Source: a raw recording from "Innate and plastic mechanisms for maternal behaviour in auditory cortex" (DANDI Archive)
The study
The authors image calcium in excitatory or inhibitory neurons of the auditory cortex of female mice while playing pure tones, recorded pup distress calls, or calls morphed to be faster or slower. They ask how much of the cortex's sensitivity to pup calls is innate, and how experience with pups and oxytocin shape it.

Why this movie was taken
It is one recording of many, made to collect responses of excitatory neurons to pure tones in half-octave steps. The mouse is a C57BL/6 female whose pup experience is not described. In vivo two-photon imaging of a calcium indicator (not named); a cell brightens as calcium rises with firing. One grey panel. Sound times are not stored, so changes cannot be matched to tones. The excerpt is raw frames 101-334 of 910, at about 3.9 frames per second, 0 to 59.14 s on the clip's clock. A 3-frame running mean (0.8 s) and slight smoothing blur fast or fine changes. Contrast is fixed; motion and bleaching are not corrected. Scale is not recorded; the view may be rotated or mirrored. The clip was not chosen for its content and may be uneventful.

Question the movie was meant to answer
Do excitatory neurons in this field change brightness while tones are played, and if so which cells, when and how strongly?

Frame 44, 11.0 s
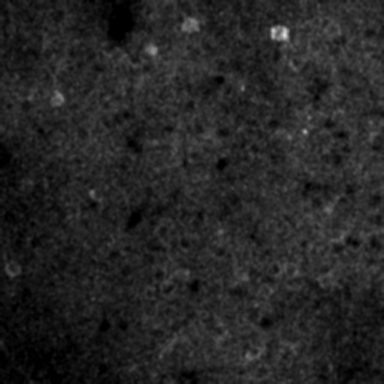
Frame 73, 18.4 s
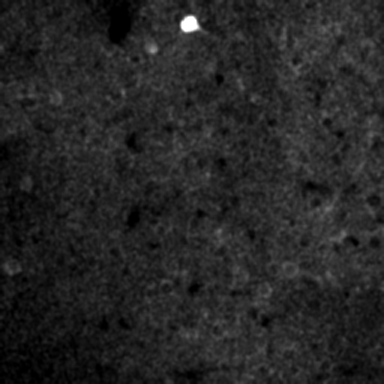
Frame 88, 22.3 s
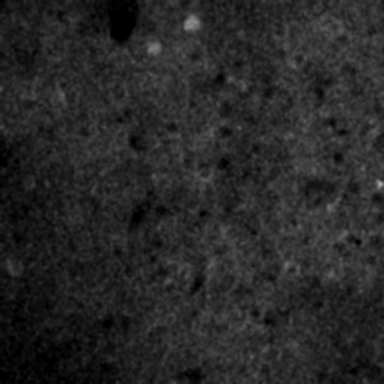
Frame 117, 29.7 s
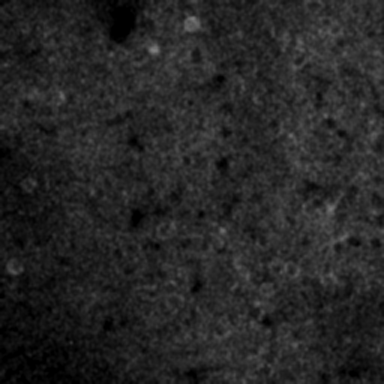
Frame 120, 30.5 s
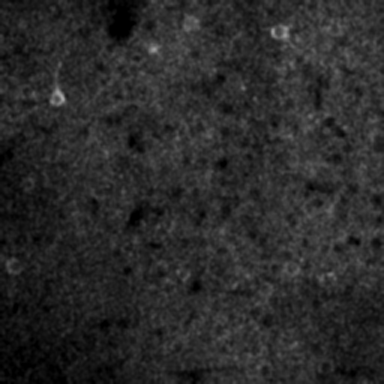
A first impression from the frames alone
Two distant excitatory neurons and the neuropil share a beat of about 5.1 s, with skipped beats. Seen: ring-shaped cell onsets near 9.5, 14.5, 30.0, 40.2, 45.3 and 55.3 s all fall close to multiples of 5.1 s. The pyramidal cell joins on most of these beats and also fires near 35.6 s, and neuropil rises by about 5-8 per cent on most active beats. Beats expected near 20, 25 and 50.4 s have no convincing somatic response. Inference: a sound repeated at a fixed interval, effective only for some tones, is the simplest cause. An internal slow rhythm or arousal cycle is the rival. Sound times are missing, and the tissue shift around 20-22.5 s could hide a weak response on the 20 s beat.

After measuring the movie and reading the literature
Two cells follow a 20-frame trial clock
In one mouse, two far-apart neurons brightened only on a strict 5.12-second grid (10 of 10 clear onsets), most likely because a tone was played every 20 camera frames, but the sound times are missing and fewer than half of the field's other events keep the grid.

The tests that would settle the cause, tone times and a silent recording of this field, cannot be run, and the substitute, the same clock in other tone movies, is met clearly in only 1 of 3. What follows is limited to two cells in one mouse.

The pattern is there. Two neurons about 225 px apart, one ring-shaped and one pyramidal, have ten clear calcium onsets, and 10 of 10 fall within raw-frame phases 19-2 of a 20-frame cycle, 5.12 s. Random onsets give p=0.0008 (ring) and 0.006 (pyramidal) even with the period free, and the ring cell's best period is 20.0 in both halves of the clip. Because these cells were picked for their regularity, I ran an unselected test: 9 of 30 active sites pass at 5% false discovery, and 14 of 29 onsets fall near the beat against 7.2 expected (p=0.026). The other 15 do not, so the grid is not a property of the whole field.

The neuropil part is weaker. Its average is locked (p=0.0004), but no single beat exceeds its off-beat maximum of 8.7%, and its best period in the first half is 15.5 frames. Image correlation is also phase-locked, so small z motion is not excluded. 'Skipped' beats need correction: the ring cell answers weakly near 20 and 35 s; beats near 4.6, 25 and 50.4 s are empty in both cells.

The likely cause is one sound per 20-frame trial, about 88%. A brain rhythm has no reason to equal a whole number of camera frames or to start at phase zero of the recording. File lengths of 910 and 1450 fit 45 and 72 such trials plus 10 frames (inference). Replication is mixed. NV66 repeats it in neuropil and in one cell (4 of 4 onsets), though its pooled onsets favour 16.5 frames. NV64 tone trains are marginal. NV140 tones fail for somata (11 of 58, p=0.93). Both pup-call movies lack it. Tuning, response failure and arousal as reasons for the skips are all untested.

The 3-frame averaging may shift onsets by one frame but cannot create this period; the excerpt covers only 11 full trials. The source paper could not be opened. The nearest work opened, PMC11538960, plays tones at 5-s intervals and measures such responses routinely. No new biology is left; only the probable trial clock of this file is added. The late vessel-side cell rests on three post hoc onsets, p=0.40 with the period free.

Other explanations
1. Internal slow rhythm or arousal cycle, about 5%: the weak replication and lack of silence leave it open; against it, an integer frame number, zero phase, and ring period 20.0 in both halves.
2. Sound-evoked startle, whisking or arousal as a contributor, about 20%, mainly for neuropil: would also be beat-locked. No behaviour or pupil data; xy speed not locked. Such movements are known (abstract opening of PMC13326863).
3. Artefact (z motion, light leak, laser, splices), about 3% for the somata, about 10% for the neuropil: no duplicates; dark spot flat; but image correlation is phase-locked (p=0.004) and z was not measured.
4. Neuropil rise only out-of-focus or dendritic light from the somata, about 15% as sole cause: tissue beside the ring cell rises up to 25%; far tissue still rises 4.1% on trial 6 when neither cell responds.
5. Chance selection of two regular cells, about 1%: answered by the unselected test (9 of 30 sites).

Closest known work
Nearest opened: PMC11538960 (passages read), mouse auditory cortex L2/3 two-photon imaging with 500-ms pure tones in random order at a 5-s interstimulus interval, neuropil subtracted at 70%. Same: stimulus spacing near 5 s and tone-evoked somatic calcium. Differs: developing mice, different laboratory, octave steps, known tones. Left as new: no biology, only the likely trial length and phase of this file.
PMC7269667 (passages read): tone-tuned neurons share signal correlations, which fall with distance for simple tuning; neuropil alters apparent tuning.
PMC8387235 (one passage read): electrophysiology with tones at 0.5-1 Hz, a different protocol.
Abstract openings only: PMC13326863, PMC8057817 and PMC5043382 (OFF responses), PMC5614559 and PMC7331716 (tuning heterogeneity).

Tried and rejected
Motion: shifts up to about 2.5 px, frames 83-109; locking survives registration and removal of frames 81-112. Duplicates and splices: none. A first per-trial window had a contaminated baseline and was replaced. Pooled onsets in a check (concentration 0.61) included one duplicated pair and hand-picked cells; replaced by the unselected test. Earlier statement that somatic locking repeats nowhere: corrected, one NV66 cell does. Processing: a centred 3-frame mean can advance an apparent onset by about one frame and blur it, but cannot create a 20-frame period; fixed contrast and clipping affect amplitude (mainly the vessel-side cell and lumen), not onset frames; the excerpt holds 11 full trials of about 45, so it limits how far the period can be trusted. Tone order and tuning: not testable.

